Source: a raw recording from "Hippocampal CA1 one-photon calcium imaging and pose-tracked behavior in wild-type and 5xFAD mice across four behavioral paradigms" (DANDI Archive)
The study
A miniscope collection from hippocampal CA1 of freely moving mice in open fields and a contextual fear task, made for asking how CA1 cells represent place, movement, objects and context across days, genotypes and treatments. Drug and 5xFAD groups belong to other paradigms in the collection.

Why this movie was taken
It is one of many recordings, not chosen for what it shows. A wild-type female, 7 months old, explores a round 98 cm arena with black floor stripes of different widths, in the first of two sessions a week apart. Neurons express GCaMP6s (brighter when calcium rises), imaged one-photon through a GRIN lens. Left: fluorescence, fixed contrast. Right: local dF/F above each pixel's 30th percentile in the clip, diffuse background removed, black 0 to white +25.4%; field-wide changes show only on the left. The clip is 59.43 s, from 279 s into the session; 178 frames, each averaging 10 raw frames (about 0.34 s), so fast events are blurred. Motion corrected; bleaching not. Pixels 2.53 µm. Scored behaviour: speed 1-2 cm/s until about 38 s, then 2-16; rearing (auto-scored) at 10.9-18.4, 27.4-30.9, 31.3-33.6, 34.8-35.3, 37.0-37.7, 39.2-40.7, 43.2-46.4 s; by the wall 38.8-40.6, 42.3-46.2 s, otherwise centre; medium stripe 48.0-48.6 s, narrow stripe 51.9-53.2 s.

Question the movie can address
Which parts of the field change in fluorescence, when, and does this relate to the mouse's movement, rearing or position?

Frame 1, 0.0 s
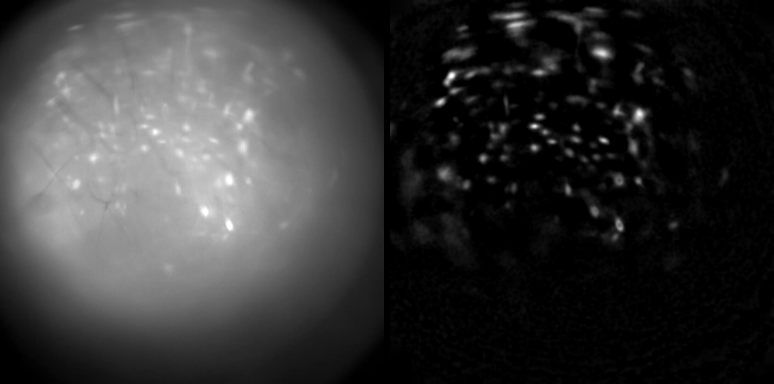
The film looks down through a GRIN lens onto hippocampal CA1, where a sheet of neurons, probably mostly pyramidal cells, carries GCaMP6s. When a cell fires a burst, calcium enters through voltage-gated channels, the sensor brightens, and the signal decays over a second or so, so each flash reports recent spiking rather than single spikes. In other work, CA1 cells fire sparsely at particular places during locomotion, under theta rhythm, and in brief synchronous groups, often with sharp-wave ripples, during stillness. This clip can ask which mode appears as the mouse goes from near-stationary to rearing and walking.

At the start the mouse is almost still in the arena centre, yet dozens of compact somata across the upper and middle field are above their own baselines together. That fits a population burst already under way or decaying, but one frame cannot separate it from sustained activity, and uncorrected bleaching could add to it. The brightest lower-right somata look ring-like in dF/F because their centres already sit at the detector's limit, so their true calcium level is underestimated and the rings say nothing about a sensor-free nucleus. Broader, softer patches probably come from out-of-focus cells and neuropil. Dark branching lines are blood vessels, whose haemoglobin absorbs the light.

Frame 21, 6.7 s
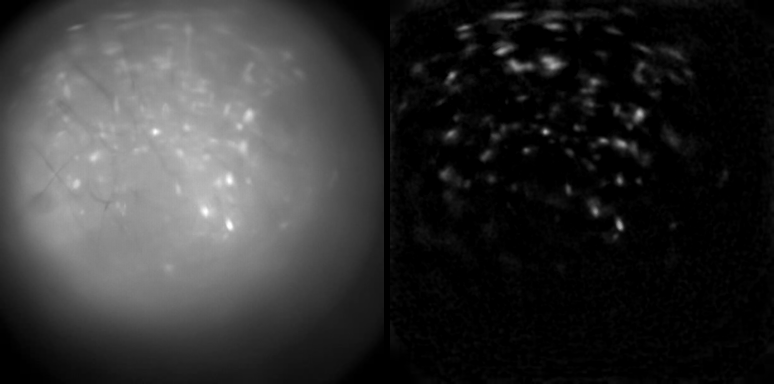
CA1 activity is now a relay of individual cells over a shared glow that wavers rather than steadily fades, with the mouse still nearly stationary and not rearing. Many compact somata in the middle of the field, raised together at the start, dim gradually over about 6 s rather than dropping within the second or two expected after one burst. This weakens my earlier reading of a single decaying population burst: continued, declining firing fits better, though slow focus drift could contribute. Shared fluorescence dips about 5% by 3.4 s, is back at its starting level by 4.4 s, and is about 6% down at 6.7 s, so bleaching is at most a small part of the decline.

Bleaching also cannot explain the cells that rise against this trend. Toward the upper edge, two neighbours brighten by 2.4 s, another nearby peaks at about 3.4-4.4 s and then fades, and by 5.7 s elongated sources on the right of the mid-field brighten. Such staggered timing suggests different neurons bursting in turn, not one shared event. Since the animal hardly changes place, these bursts probably reflect internally driven activity or small head and posture changes, but 0.34 s averages cannot show whether ripples accompany them.

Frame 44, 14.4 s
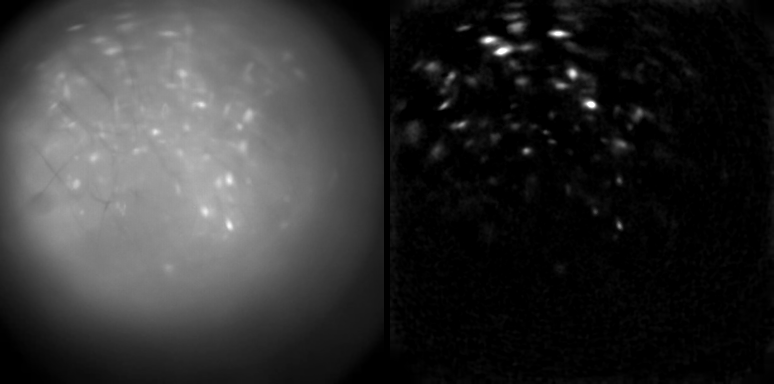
CA1 draws many neurons into one loose cluster of bursts while the mouse is still nearly motionless, about 2 s before the rear that starts at 10.9 s. Between 8.1 and 9.4 s some twenty sources, spread from the upper edge to the right of the mid-field, begin to brighten within about a second, more than chance overlap of independent cells would usually give. A partly synchronous population event fits; in other work such CA1 ensembles occur in immobile mice outside ripples, locked to theta (PMC12517686), so ripples cannot be assumed here. Preparation for the rear is another possibility.

Cells also keep their own timing. A soma near the upper edge is bright by 8.1 s and still bright at 14.4 s, so it probably fires repeatedly, since GCaMP6s should largely decay within a few seconds. In mid-field one cell peaks by 8.1 s, its neighbour at 9.4 s and a third at 10.7 s, each then weakening. During the rear two elongated cells on the left brighten in turn, at about 11.8 and 13.1 s, and by 14.4 s several upper-field somata have newly brightened together, some 3 s after onset. This could reflect posture or head direction, but internal sequences would look the same. The rear brings no field-wide jump; shared fluorescence instead sinks about 7% from 11.1 to 14.4 s, and fewer cells are raised.

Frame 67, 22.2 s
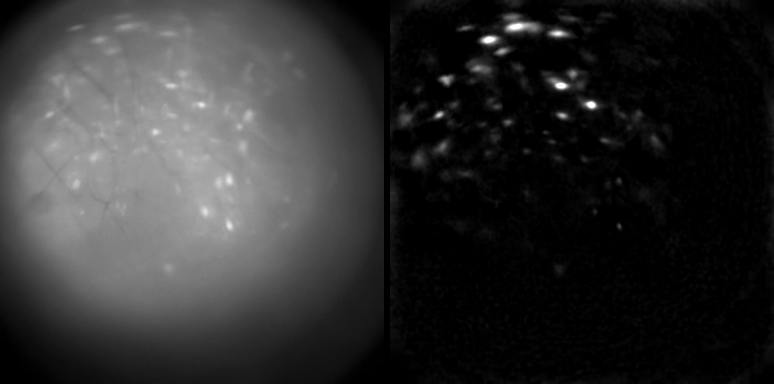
CA1 continues its staggered bursting as the mouse comes down from the rear at 18.4 s and stays nearly still. Shared fluorescence is lowest late in the rear, at 15.8 s, climbs about 7% before the rear ends and about 9% by 20.8 s, then falls back by 22.2 s although the mouse is neither rearing nor walking, so these swings are not locked to posture. A broad, probably out-of-focus source on the left flares at 15.8 s and fades over the next few seconds. An upper-edge soma strengthens to a peak near 18.1 s, before the rear ends, and remains bright past 20 s. Other cells follow: two on the left by 19.5 s and one in mid-field at 20.8 s.

Some neurons return. One of the upper pair bright at 14.4 s dims, then brightens again by 22.2 s alongside a newly bright neighbour, and a mid-field cell likewise weakens and recovers. Because these cells are active both during and after the rear, a response to upright posture alone explains them poorly; recurring internal activity, or tuning to the unchanged location, fits better. Several lower-right somata stay bright in raw fluorescence but have sunk close to baseline in dF/F, so they probably have high resting signal rather than fresh bursts.

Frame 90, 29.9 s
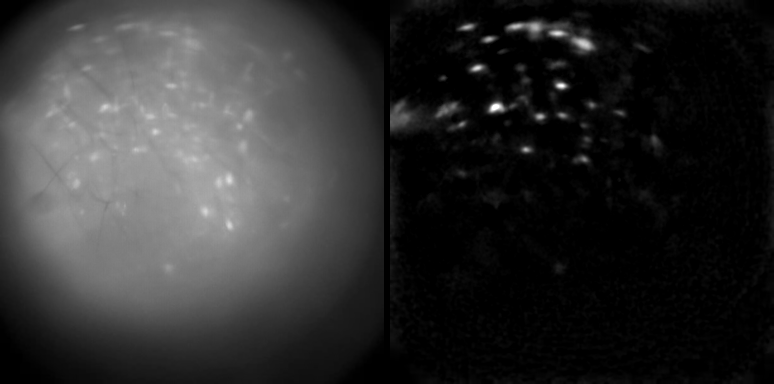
CA1 shifts activity onto a partly new set of neurons soon after the second rear begins at 27.4 s. Before it, with the mouse nearly still, several cells on the left brighten by 24.8 s and some stay bright through 26.2 s, then fade, a decline already visible as the rear starts. A neighbouring mid-field cell peaks at 24.8 s, dims, and strengthens again by 28.5-29.9 s, so it probably fired separate bursts.

Between 28.5 and 29.9 s, several somata in the upper and middle field turn on, along with a broad patch at the left edge that also shows in raw fluorescence, probably out-of-focus cells or neuropil. Recruitment begins 1-2 s after onset here, against about 3 s in the first rear, so it follows both rears but without a fixed delay, and a posture-linked contribution stays only possible. Other upper and mid-field cells stay active across the onset, and comparable turnover occurred before it, so ongoing internal sequences could equally explain the timing. Shared fluorescence changes by only a few percent and ends no higher than before the rear.

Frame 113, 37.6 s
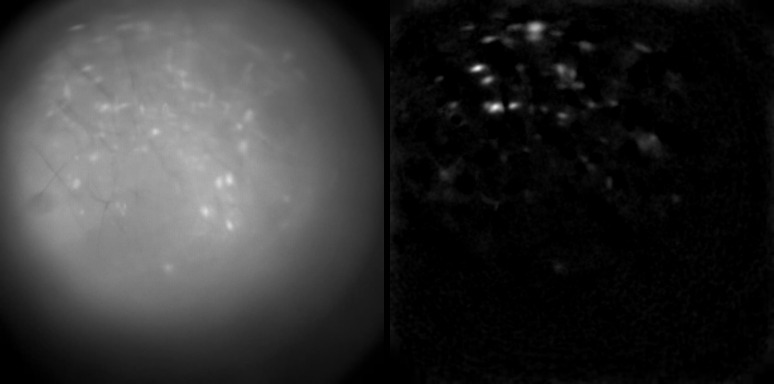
CA1 keeps a few neurons repeatedly active while others drop out, and this turnover does not follow the string of short rears. The left-edge patch fades after 31.2 s and is faint by 32.6 s, although the mouse is rearing again. A lone mid-field soma fades over the same few seconds. To its upper right, a bright cell weakens as its close neighbour strengthens by 33.6 s, while an upper-edge soma flares at 34.9 s. Shared fluorescence sinks to its lowest so far at 33.2 s, late in one rear, rebounds about 6% by 34.2 s, then sags again.

Two upper-left somata re-brighten at 36.3 s after dimming, so they probably fired again rather than simply decaying. Each now has a newly active neighbour, and these stay bright at 37.6 s. This group appears between rears, which weakens my case for posture-linked recruitment, though a delayed effect of the brief 34.8-35.3 s rear remains possible. Recurring activity at a nearly fixed location fits better. Faint lower-left patches trace vessel outlines; vessel shadows shallow as the shared glow falls, so these patches need not reflect spiking.

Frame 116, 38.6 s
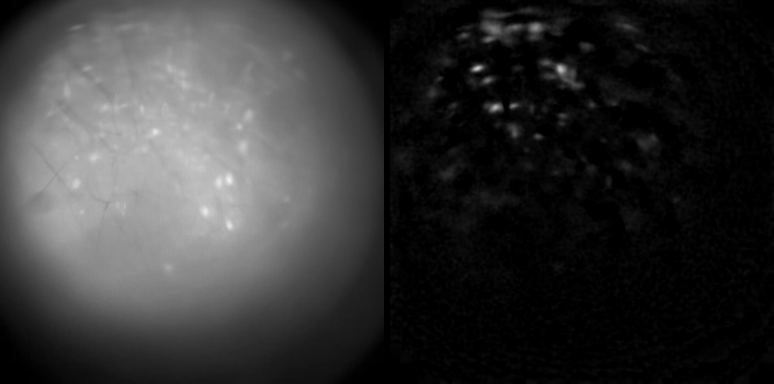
CA1 now shows its largest field-wide rise so far, starting in the last short rear (37.0-37.7 s) and steepening as the mouse begins to walk, at about 38 s. Raw fluorescence between somata is already climbing by 37.6-37.9 s and by 38.6 s stands about 10% above its 37.6 s level, in nearly equal proportion over the whole field, unlike the earlier cell-by-cell relay. Summed calcium in out-of-focus dendrites, axons and cells probably contributes, since in other work locomotion engages theta rhythm. A movement-related focus shift could add to it. Blood volume explains it poorly: in running rats it increases in CA1 (PMC7713412), which should absorb more light and dim the field. One movement onset cannot settle the cause.

Individual cells do not all follow. A cluster in the upper middle field and patches along the upper edge strengthen, and a mid-field source appears by 38.6 s, while the upper-left somata bright at 37.6 s weaken in dF/F. This suggests turnover as walking starts, though the brighter background could lower their apparent contrast. The many faint new patches may be residual background or focus change rather than newly firing cells.

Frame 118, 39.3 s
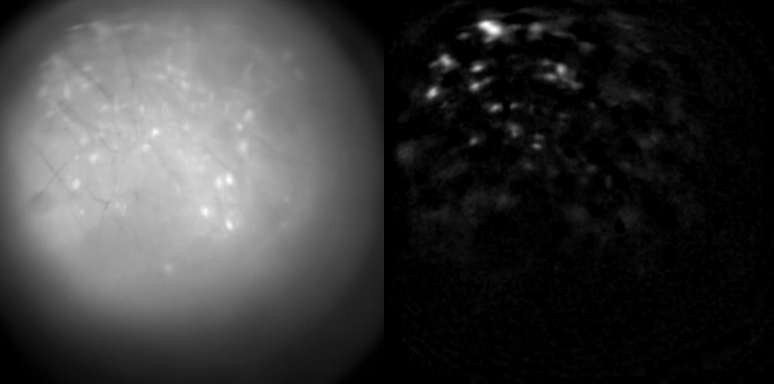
CA1 is now recruiting individual neurons on top of a field-wide rise that is still building, as the mouse walks up to the wall (38.8 s) and begins to rear (39.2 s). Raw fluorescence between somata climbs again at 38.9 and 39.3 s, to nearly 20% above its level at the end of the last rear. Somata and vessels keep their outlines, so a large focus shift is unlikely to be the whole cause, but a small one remains possible alongside summed neuropil calcium.

Two sources at the far upper left, faint at 38.6 s, turn on by 38.9 s and strengthen, while an upper-edge source flares strongly. A close mid-field pair also brightens, and another soma to its left follows by 39.3 s. One upper-left soma dims as its neighbour below strengthens, so the active set is still turning over. Most of this recruitment starts before the rear, so walking or arrival at the wall explains it better than upright posture; place tuning is plausible but needs repeated visits.

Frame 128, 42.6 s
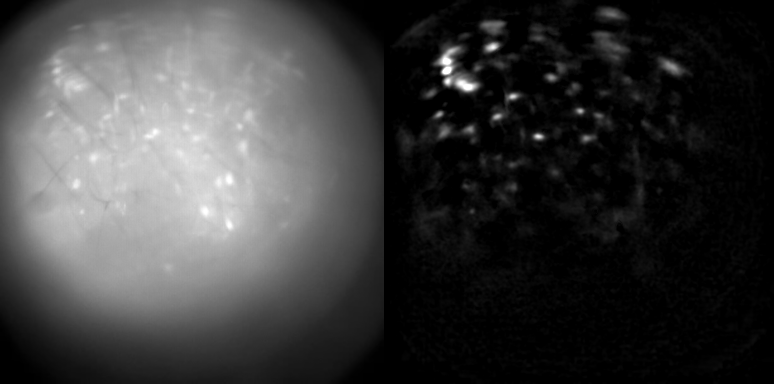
CA1 swaps much of its active set as the mouse finishes the wall rear (40.7 s) and briefly leaves the wall, with the strongest local activity so far coming afterwards. During the rear, a small left-hand group turns on by 40.0-40.3 s and an upper-middle soma peaks, then both weaken, while the upper-edge flare subsides. One upper-left soma strengthens from 40.3 s. By 41.6 s a close neighbour and a broader source beside it join, bright enough to stand out in raw fluorescence, and all stay bright at 42.6 s. Sustained or repeated bursting probably maintains them.

Mid-field somata and an elongated source at the upper right also switch on between 41.0 and 41.6 s, so recruitment is widespread but selective. Leaving the wall, turning or the new location could drive it; the continued rear cannot, since it had ended. Thin lines appearing in mid-field may be dendrites, or vessel edges exposed by slight focus shift, which could also sharpen some somata. Raw background remains raised, without another comparable jump.

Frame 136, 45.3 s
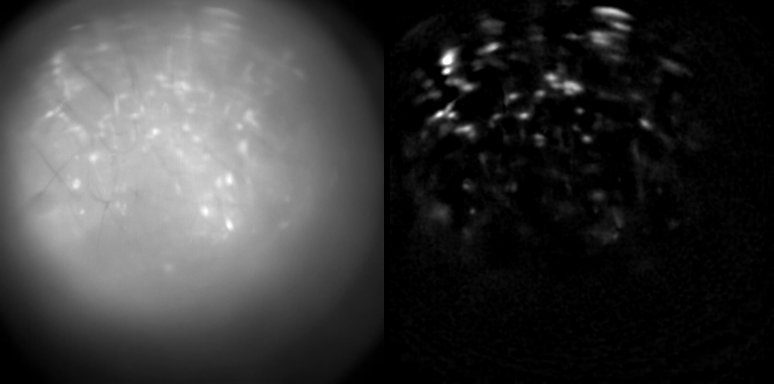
CA1 replaces part of its active set as the mouse, back at the wall since 42.3 s, rears again at 43.2 s. In the upper-left group, the broad source fades mostly between 43.0 and 43.6 s, while two compact neighbours stay bright and probably keep bursting. Their persistence across the return weakens my suggestion that leaving the wall drove the whole group.

By 43.6 s a close pair below them strengthens and a bright mid-field soma drops out. An upper-middle cell peaks around 43.6-44.3 s, its neighbour joins by 44.0 s, and a clustered source is bright in raw fluorescence there by 45.0 s. This staggered recruitment could reflect wall, posture or internal sequence, which overlap here. Meanwhile shared fluorescence falls about 6% between 44.3 and 45.3 s, as the rearing mouse slows to about 3 cm/s.

Far upper-edge sources also intensify, but on the opposite side from the one that flared at the first wall visit, so different cells are active on this return to the wall. Vessels on the left look sharper by 45.3 s, so a slight focus shift may contribute to these streaks and to a thin line beside the left pair, perhaps a dendrite.

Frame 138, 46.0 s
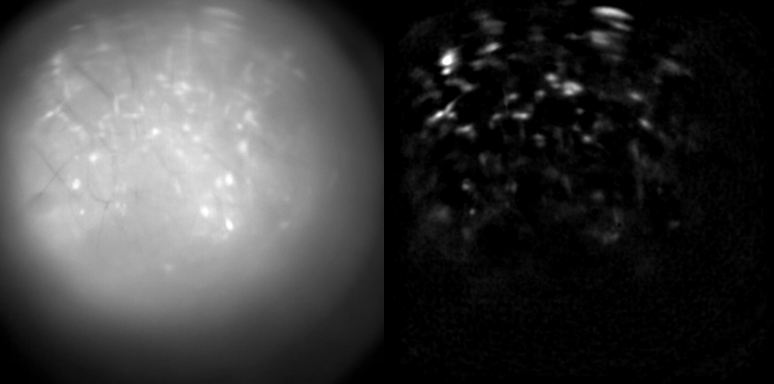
CA1's shared signal rebounds from a dip while its active set stays mostly the same, as the mouse finishes the wall rear (scored until 46.4 s). Raw fluorescence between somata is lowest at 45.3 s, already up about 3% by 45.7 s and about 7% by 46.0 s across most of the field, including areas with few resolved cells. It thereby just passes its 44.3 s level, so this is largely a recovery rather than a second step like that at walking onset. The earlier rise also began around the end of a rear as movement resumed, which favours a link to moving or preparing to move over upright posture itself, though two events are few. Summed neuropil calcium could produce it; a mid-field vessel looks slightly more distinct, so focus shift remains possible.

Local activity is steadier. The upper-left pair and far upper-edge sources persist, consistent with continued bursting or slow decay, while an upper-right source strengthens from 45.7 s and a few mid-field somata weaken. The lower-right somata brighten in raw fluorescence but now reach the detector's limit, so their low dF/F cannot show whether they fire.

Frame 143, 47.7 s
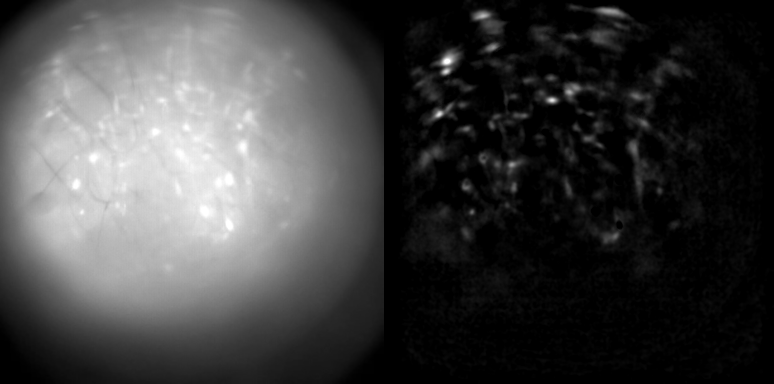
CA1 moves into a higher shared state and hands activity from earlier cells to new ones as the mouse leaves the wall (46.2 s), comes down from the rear (46.4 s) and walks off at about 12 cm/s. Raw fluorescence between somata holds level from 46.0 to 47.0 s, then climbs another 6% by 47.7 s, in similar proportion across the field. This rise follows the rear, so upright posture cannot sustain it; summed neuropil calcium during renewed movement is plausible, with focus change still possible.

In the upper-middle cluster, one bright source weakens while its close neighbour turns on by 46.7 s and becomes the brighter of the two. A diffuse left-edge patch also appears by 46.7 s, probably out-of-focus cells or neuropil, and small mid-left sources follow from 47.0 s, one ring-like because its centre has reached the detector's limit. Meanwhile the upper-left pair dims slowly but stays bright, as does the elongated source below it, and the right upper-edge flare declines. The new recruits precede the medium stripe (48.0 s), so standing on it did not trigger them.

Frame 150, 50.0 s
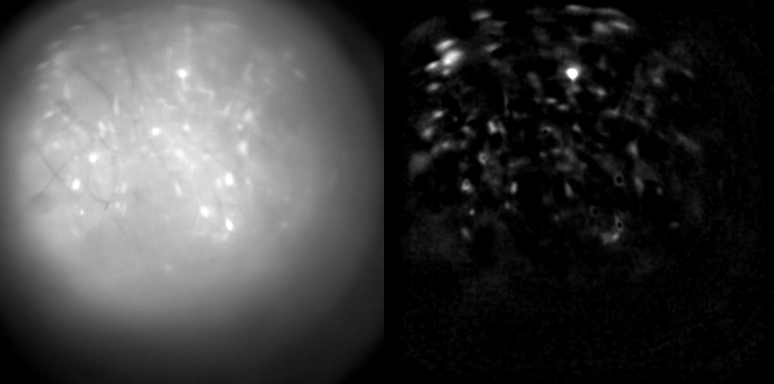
One CA1 neuron in the upper middle field now bursts strongly while the active set around it turns over. Its soma is barely above background at 49.0 s, bright by 49.4 s and at the detector's limit from 49.7 s, so it climbs within about a second but its true peak is hidden. Continued spiking or the slow GCaMP6s rise after a burst could produce that climb. The mouse left the medium stripe at 48.6 s, so a stripe-exit or place response is possible, but one crossing cannot separate either from movement or internal activity.

Just below it, the source that had taken over the cluster fades gradually. In the upper-left group, a leftward neighbour strengthens by 49.0 s and another above joins by 49.7-50.0 s; a mid-left source also strengthens. Shared fluorescence reaches its highest so far at 48.3 s, while the mouse runs at about 15 cm/s, then falls about 6% by 50.0 s. The soma brightens as that glow falls, so a field-wide cause is unlikely.

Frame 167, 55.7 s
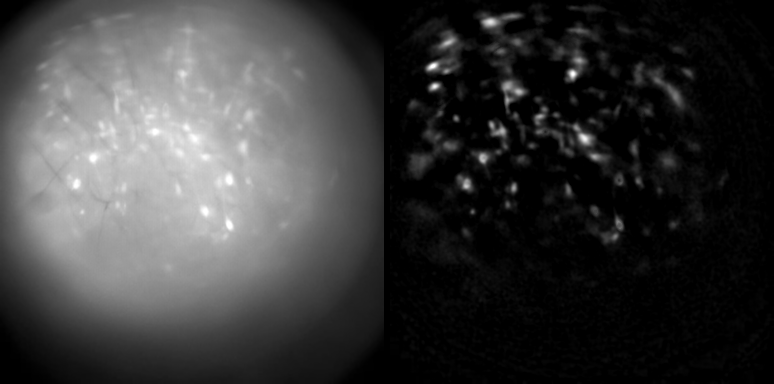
CA1 hands activity from the strongly bursting upper-middle soma to a new mid-field group around the time the mouse crosses and leaves the narrow stripe (51.9-53.2 s). The upper-middle soma stays at or near the detector's limit until about 54 s and then fades, so some 4-5 s of high calcium suggests continued spiking. In the upper-left group, the broad source dims as a small neighbour below it joins by 52.0 s, and another soma below them turns on by 54.1 s.

Shared fluorescence dips at 51.0 s, rises again to a second crest at 54.1 s as the mouse speeds up to about 16 cm/s, then falls 9% by 55.7 s as it slows. This repeats the link between movement and the shared glow without any rear or wall.

Small sources and fine, branching signals emerge across the middle by 54.7 s, and a soma at their right end brightens strongly by 55.7 s. Closely packed somata and dendrites could produce this pattern, with slight focus shift contributing. Their delay after the stripe favours a later position, movement or internal activity over stripe contact itself. Only some cells, including the mid-field soma and an upper-edge one, truly brighten while the shared glow falls; many others gain dF/F only because they dim less than their surroundings.

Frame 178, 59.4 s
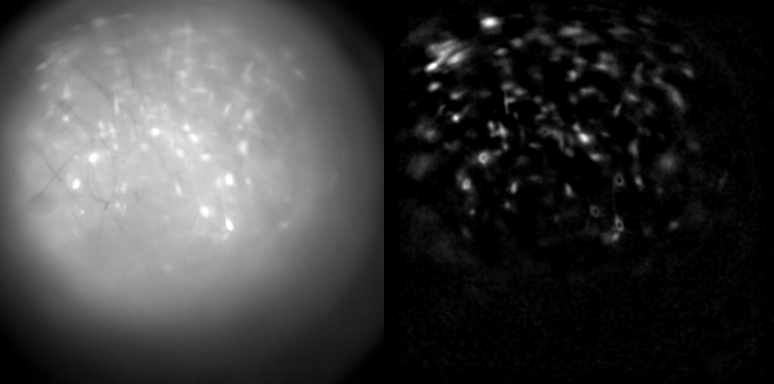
CA1's shared glow falls to a trough and recovers with the mouse's speed, while its strongest activity shifts from the mid-field group toward the far upper left, in the centre with no rear, wall or stripe contact scored. Shared fluorescence reaches its low at 56.4 s, when the mouse has slowed to about 2 cm/s, and regains about 9% by 58.8 s as it speeds up to about 10 cm/s. The bright mid-field soma sits near the detector's limit from about 56 s, so its peak is hidden, but many upper-middle neighbours fade slowly.

An upper-edge source and a compact upper-left source strengthen by 56.4 s; elongated signals appear beside the latter by 57.8 s and spread by 59.4 s, while a small left soma turns on. The streaks are probably dendrites or cells stretched by lens-edge distortion, and a focus shift could add to them. The upper-edge source occupies the same place as the one that flared on reaching the wall at 38.9-39.3 s, so its activity here, away from the wall, argues against an exclusive wall response. A left soma becomes ring-like and the lower-right rings deepen as the glow recovers, because their centres are clipped.

Overall, selective turnover runs through both stillness and movement, while shared fluorescence is higher after walking begins and then rises and falls with speed. One minute cannot separate place coding from movement or internal sequences.

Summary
CA1 neurons fire sparsely in bursts. Each burst lets in calcium that GCaMP6s reports over about a second or more, while out-of-focus cells and neuropil add a shared glow. At 0.0 s many cells are raised together, then fade over about 6 s as activity becomes a staggered relay. During near-stillness and rears up to about 37 s, small changing sets of neurons take turns and some return, with one loose cluster of about twenty onsets at 8-9 s, while shared fluorescence wavers and sinks to its lowest at 33.2 s. It starts to climb by 37.6-37.9 s, just before and during the onset of walking, reaches its highest at 48.3 s (nearly half again above the low), and has a second crest at 54.1 s and a trough at 56.4 s. Local turnover continues, with an upper-left group from 41.6 s, an upper-middle soma bright from 49.4 s, a mid-field soma from 55.7 s and far upper-left sources by 59.4 s. Because shared fluorescence recovers repeatedly, bleaching alone cannot explain its course. Slow focus change probably shapes some of these signals, and the brightest somata reach the detector's limit before about 13 s and again from about 46 s, which hides their peaks and makes false rings.

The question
The movie answers this partly. It clearly shows what changes and when: selective turnover mainly in upper and middle somata, plus a field-wide signal that changes in nearly equal proportion everywhere. That shared signal follows movement. It rises as walking begins and, after 38 s, rises and falls with speed about half a second behind it (correlation about 0.7 over ten 2 s bins): dip at 45.3 s, crests at 48.3 and 54.1 s, trough at 56.4 s when the mouse nearly stops, and recovery. In three of five comparison recordings, from three other mice, shared fluorescence also goes with speed, so the link is not peculiar to this clip, though it is weak in the others. Neuropil calcium is a plausible cause and focus change may contribute. Blood volume is unlikely, because in rats it increases in CA1 with running (PMC7713412), which should dim the field. Rearing has no consistent effect: shared fluorescence sinks during some rears but also swings between them, and cells are recruited both during and between rears. Position is not resolved. Wall visits overlap with rears and movement, each stripe is crossed once, and an upper-edge source active on reaching the wall at 39.3 s is active again in the centre from 55.4 s.

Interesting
1. The fine pattern of sources drifts away and partly comes back. Mid-left somata lose contrast from 0.0 s to about 39 s and regain it by 55.7 s, small sources beside the lower-right somata nearly vanish at 29.9-39.3 s and return by 47.7 s, and fine texture falls smoothly until 37 s, then climbs from about 40 s. A slow shift and partial return of the focal plane fits (moderately sure), but most vessels keep their contrast to within roughly 20%, so it must be small, and a returning ensemble could add to it. The lower-right somata themselves are clipped at both ends and cannot decide. A calcium-insensitive second label, or multi-plane imaging, would test this.

2. Shared fluorescence starts to rise around the ends of two rears (from 37.6 and 45.3 s), and later swings with speed without any rear. Movement, or preparing for it, is therefore a better explanation than coming down from a rear (moderately sure). Align many movement onsets and rear endings to accelerometer, LFP and isosbestic or blood-volume signals.

3. Some cells stay active through changes of posture and place, such as the upper-left pair at 41.6-47.7 s. Prolonged spiking or slow sensor decay could explain this (moderately sure for spiking). Unaveraged frames with spike inference, and repeated visits across both sessions, would test persistence and place tuning.

